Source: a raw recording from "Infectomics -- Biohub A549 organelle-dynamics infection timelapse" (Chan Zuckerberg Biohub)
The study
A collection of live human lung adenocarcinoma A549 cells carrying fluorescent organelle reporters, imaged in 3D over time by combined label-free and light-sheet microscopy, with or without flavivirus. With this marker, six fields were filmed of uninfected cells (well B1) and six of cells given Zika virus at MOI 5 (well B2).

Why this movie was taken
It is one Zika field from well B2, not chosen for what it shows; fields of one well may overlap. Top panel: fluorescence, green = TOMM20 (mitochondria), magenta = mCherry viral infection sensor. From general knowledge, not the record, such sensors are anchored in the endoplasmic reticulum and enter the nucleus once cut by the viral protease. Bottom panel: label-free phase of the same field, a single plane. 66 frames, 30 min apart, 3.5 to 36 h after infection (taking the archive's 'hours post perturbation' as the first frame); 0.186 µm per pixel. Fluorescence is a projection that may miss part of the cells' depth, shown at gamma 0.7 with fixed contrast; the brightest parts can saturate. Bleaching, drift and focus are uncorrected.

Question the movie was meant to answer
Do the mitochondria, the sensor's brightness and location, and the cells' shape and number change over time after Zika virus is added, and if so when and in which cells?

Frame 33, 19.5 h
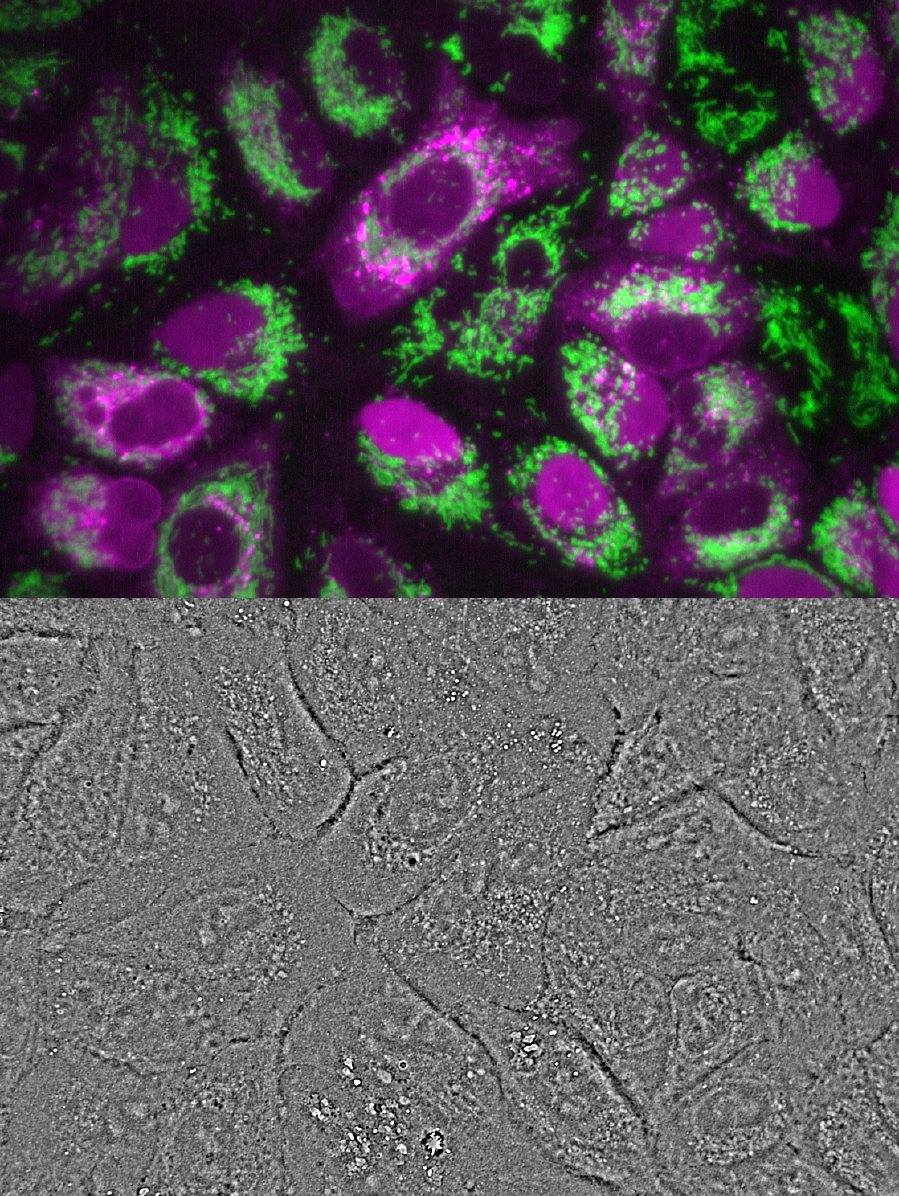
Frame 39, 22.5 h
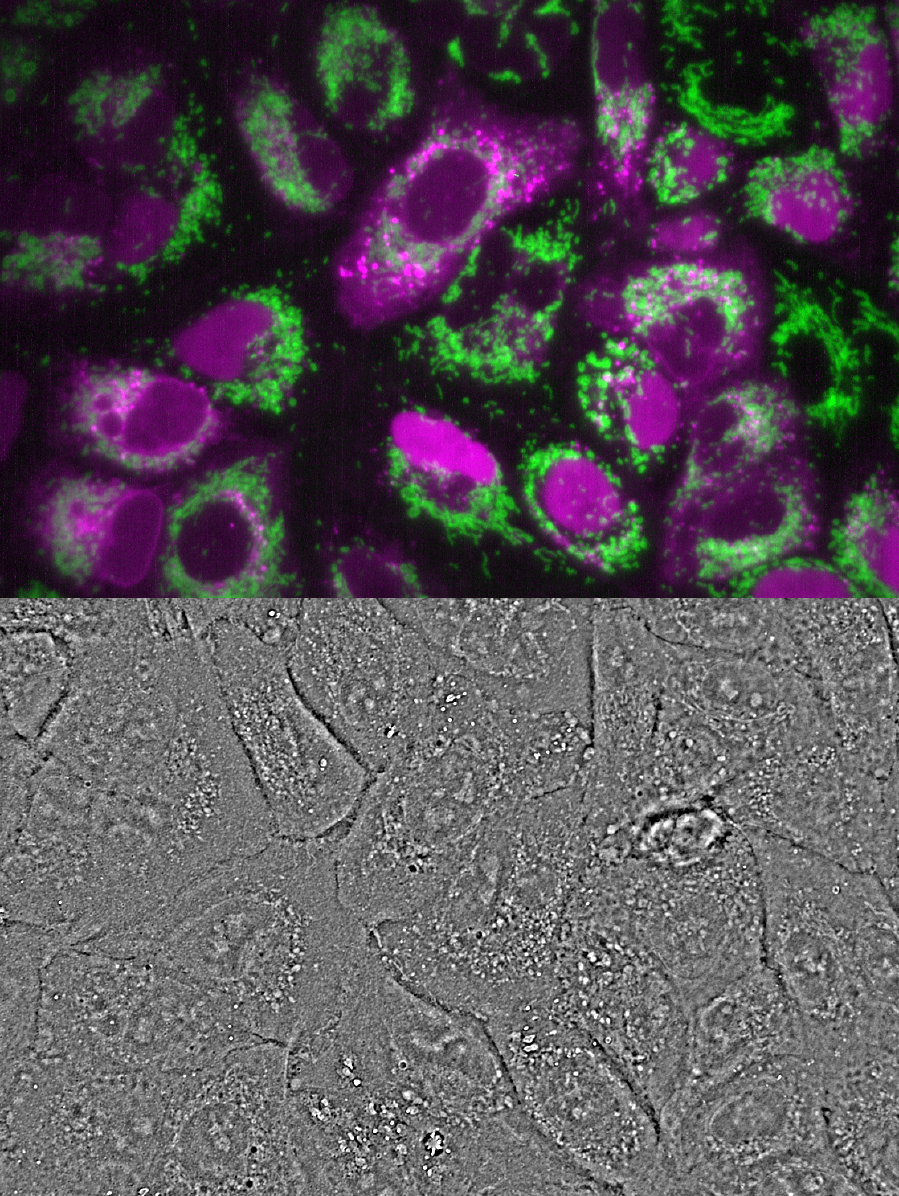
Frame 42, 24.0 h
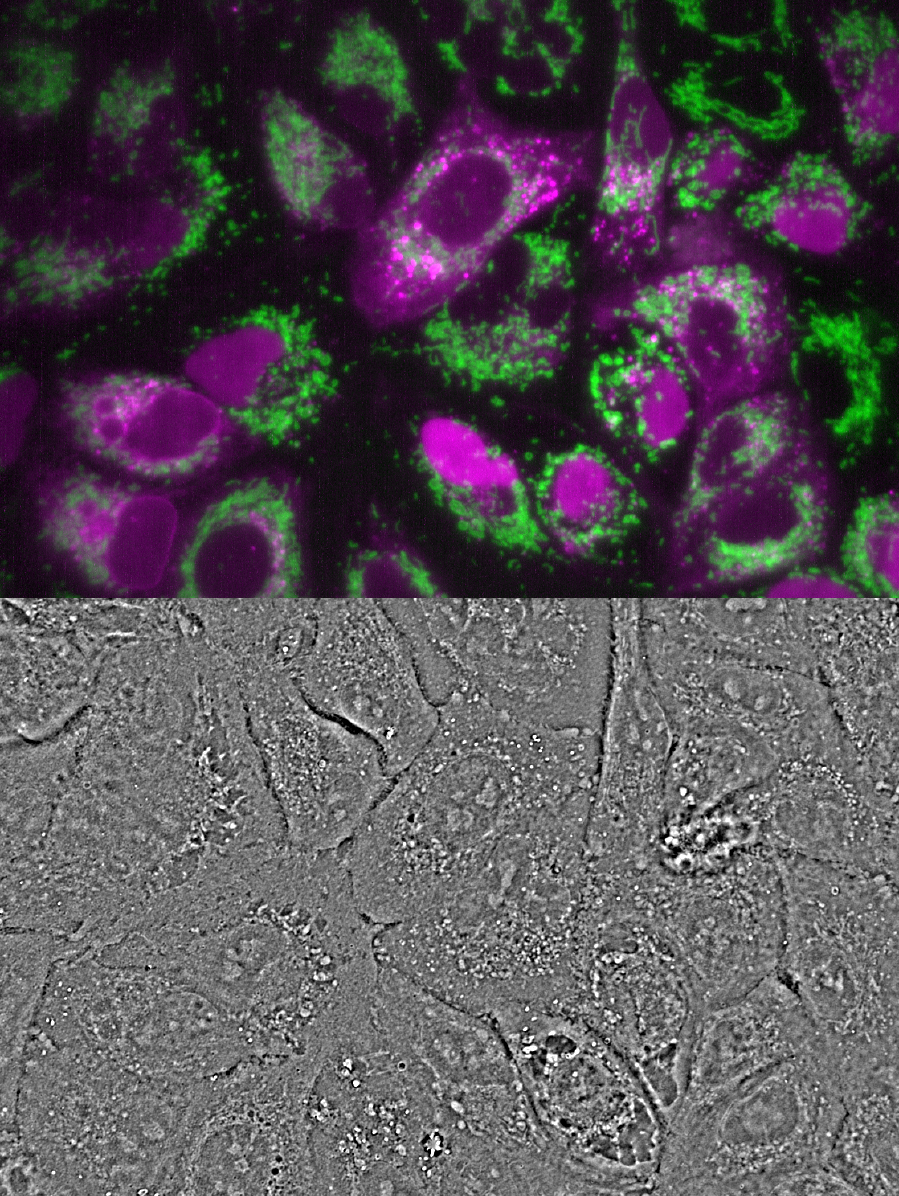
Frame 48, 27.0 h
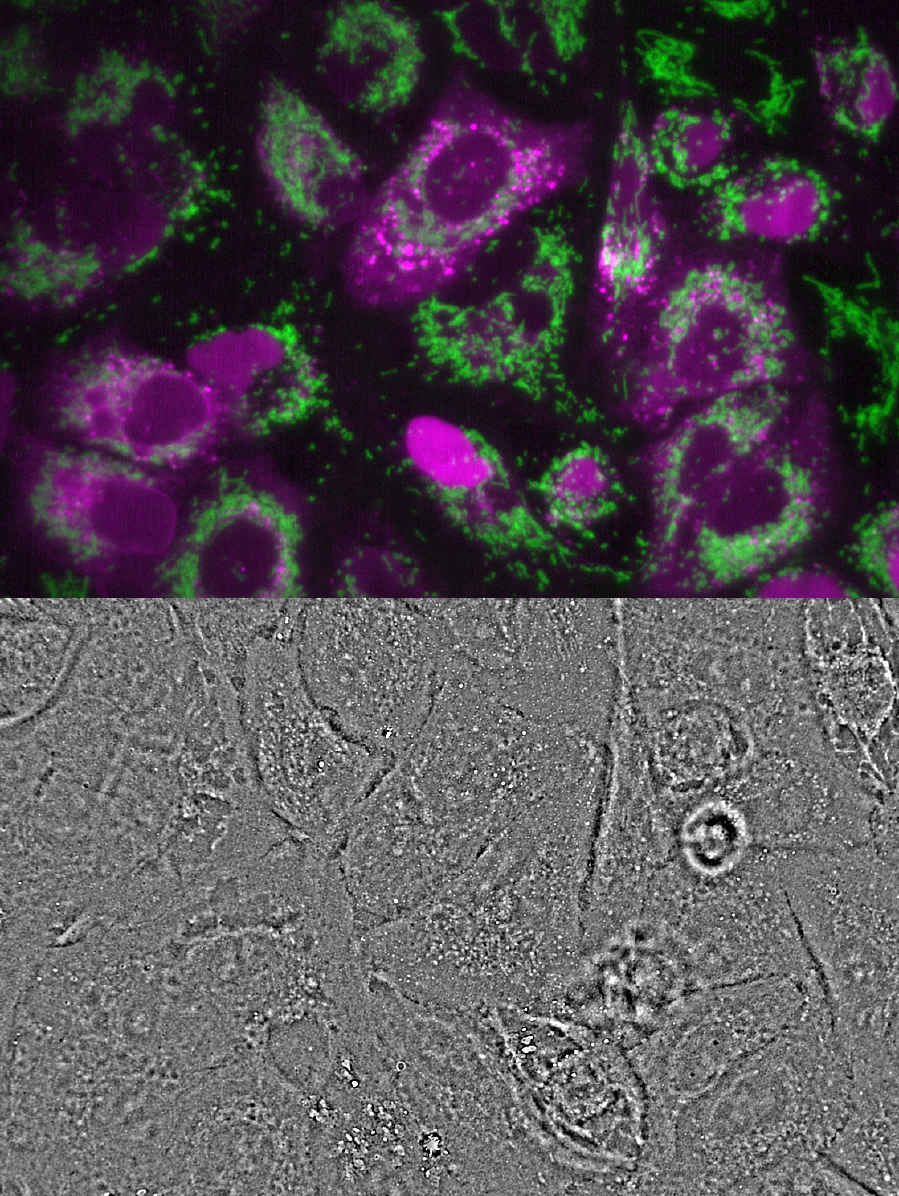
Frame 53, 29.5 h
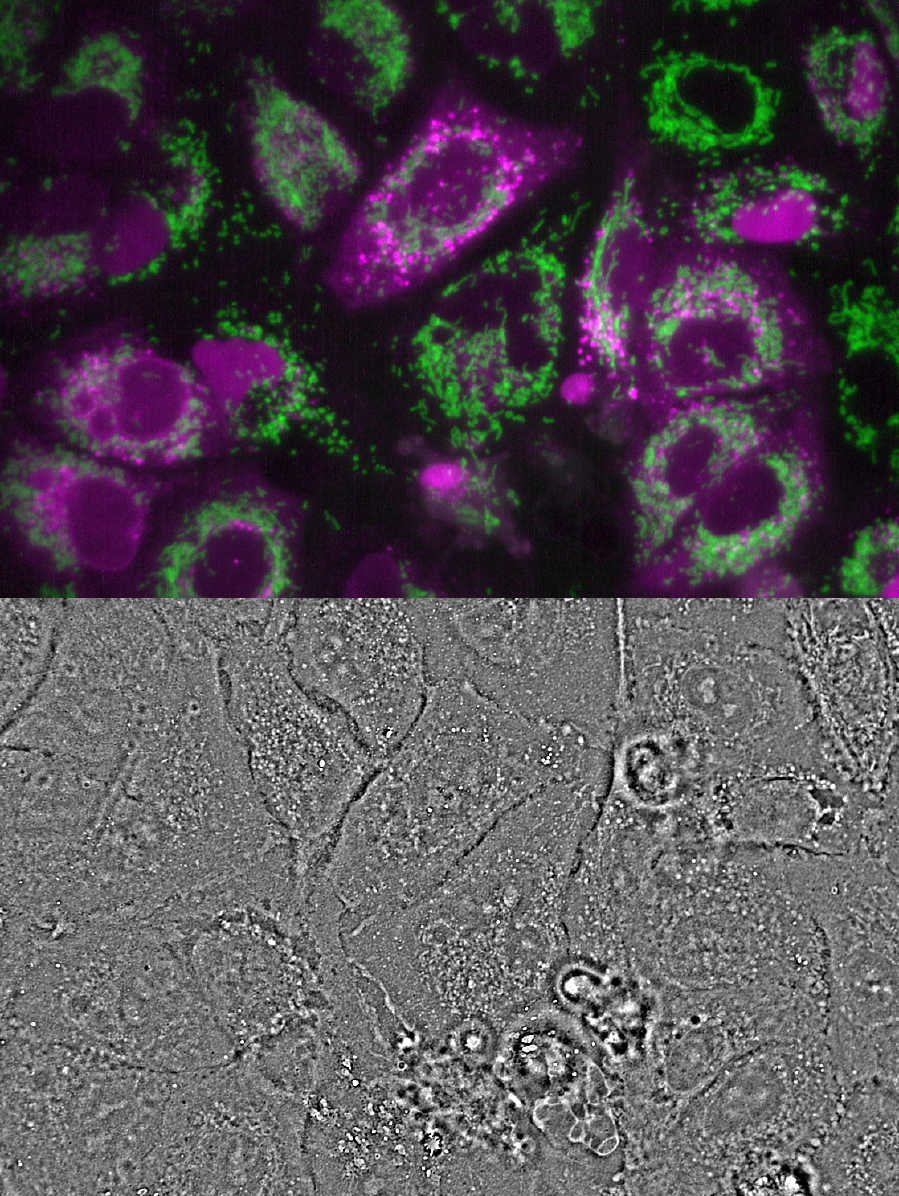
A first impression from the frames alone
Mitochondria-poor compartment forms beside the flattened face of the first strongly sensor-positive nucleus, a possible viral factory. Seen: from about 19.5 h the sensor-filled nucleus has one straighter face. Against it lies a rounded patch with few mitochondria and faint sensor, edged by TOMM20, clearest at 22.5-28.5 h and present until the cell collapses. Established: flaviviruses remodel ER and cytoskeleton into juxtanuclear replication zones. Inference: this patch may be such a zone, visible only because it displaces mitochondria and indents the nucleus. The notes describe the cell's nucleus and swollen mitochondria but not this compartment. A Golgi or centrosome region, a vacuole or a nuclear fold could look similar.

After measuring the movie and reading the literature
Zika-infected cells clear mitochondria from beside the nucleus
In 10 of 22 Zika-exposed cells with a bright infection sensor in the nucleus, and in none of 21 uninfected cells, a rounded area with few mitochondria lay against one side of the nucleus, where stained cells are known to hold the viral factory.

The test that would settle what this patch is, a label for ER, viral protein or Golgi, cannot be run on these movies. What follows is secure for the shape, and inferred for its cause.

Seen. In the named cell, small mitochondria-free spots touch the nucleus at about 15 h, earlier than first noted, and grow into a rimmed patch lasting until the cell collapses. Where it could be measured, at 22.5-26 h, it covers 30-51 µm², with TOMM20 inside at 14-18% of the rim. It contains some sensor and later looks two-lobed. Nuclear sensor was already climbing when the spots appeared, so the patch is not an earlier sign of infection.

It is not one odd cell. In shuffled tiles from frame 45, scored before decoding, 10 of 22 Zika nuclei brighter than any control had it, against 0 of 12 dimmer Zika nuclei and 0 of 21 uninfected nuclei. The ten come from three fields of one well. The blinding was imperfect and the brightness cut was chosen afterwards: at a cut of 0.22 the counts are 8/17, 2/17 and 0/21, and the contrast with dim Zika cells is no longer significant (p=0.057). With loose scoring, 2 of 21 controls also qualify. Five further positive cells, picked because they showed it, develop it over hours, some with the nucleus bent around it.

Against. Two automatic measures found no difference between groups. They also missed patches that are plain to see, so they do not show absence, but the group difference rests on scoring by eye. In the named cell one of these ratios rose again in several late frames. The lower sensor beside positive nuclei may only reflect sensor leaving the ER. The projection may miss part of the depth, so the 3D shape is unknown; persistence and recurrence make a focus fault unlikely.

Inferred. The best explanation is the published Zika viroplasm, which forms beside the nucleus between 12 and 24 h and bends it (PMC8699624); in A549, replication vesicles cluster on one side of the nucleus (PMC13288479). Two points do not fit neatly: 4 of 5 measured areas are below the 50 µm² minimum given for main compartments (PMC10754076), and mitochondria in West Nile-infected A549 cells were reported to colocalise with the vesicles. A reorganised Golgi or a vacuole remains possible.

What is left as new is small: a possible live, indirect view of a known compartment, with mitochondria around rather than in it. The 3D stacks and the archive's SEC61 marker would be the direct test.

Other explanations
1. Enlarged or reorganised Golgi/centrosome area without viral factory: about 15%. Uninfected cells have such a zone, usually holding sensor puncta and mitochondria; 2/21 controls scored liberally. The viroplasm is itself built around Golgi and centrosome, so the two overlap.
2. Virus-induced vacuole or swollen ER: about 10%. Two lobes at frames 41-46 fit; sensor inside and granular phase without a clear vacuole wall speak against.
3. Nuclear shrinkage or cell retraction leaving a space: about 5%. The nucleus does shrink; but the first spots appear about 14 h before collapse and other nuclei become concave rather than just smaller.
4. Projection or focus artefact: a mitochondria-poor area in a projection requires few mitochondria through the projected depth, but the projection may miss part of the cell, so depth and roundness in 3D are unknown. Saturation cannot make a dark patch in green; nuclear blur can add sensor signal. Persistence over more than 25 frames and recurrence argue against a focus fault.

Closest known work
Nearest: PMC8699624 (opened, passages read). Zika in SNB-19 cells gathers ER into one compartment beside the nucleus in 79% of cells at 24 h (23% at 12 h), mostly toroidal, nucleus distorted to a concave bean. Same: place, timing, nuclear shape. Differs: fixed and stained, other cell line, no mitochondria in the passages returned. Left as new: seeing it live as a mitochondria-poor area after the sensor signal begins.
PMC10754076 (opened, passages): live Zika ER clusters merge beside the nucleus, 50-300 µm². Same: live formation. Differs: ER label, mostly larger than here, no mitochondria or protease sensor in passages returned.
PMC13288479 (opened, passages): A549, Zika and West Nile vesicles cluster on one side of the nucleus in a vimentin cage by 30 h; mitochondria shown for West Nile, condensed and colocalised with vesicles. Same: cell line, one-sidedness. Differs: mitochondria here surround the area.
PMC13517270 (opened, passages): NS3 alone makes a similar compartment. PMC7381349 (opened, passages): Zika fragments mitochondria; no such zone in passages returned. PMC10766649 (opened, searched): no relevant mitochondria or indentation passage returned. PMC5915449, PMC8435300: abstracts only, perinuclear Zika factory.

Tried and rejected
Automatic segmentation of dim nuclei failed visual checks. Gap length and TOMM20 ratio found no group difference but also missed obvious positives. The idea that the patch precedes nuclear sensor was not supported in the named cell. Patch segmentation failed or missed at frames 24, 30, 36. Reference tracks in three control nuclei drifted off the nucleus in two and were not used. The idea that it is special to the named cell is rejected (10 strict cases in three fields).

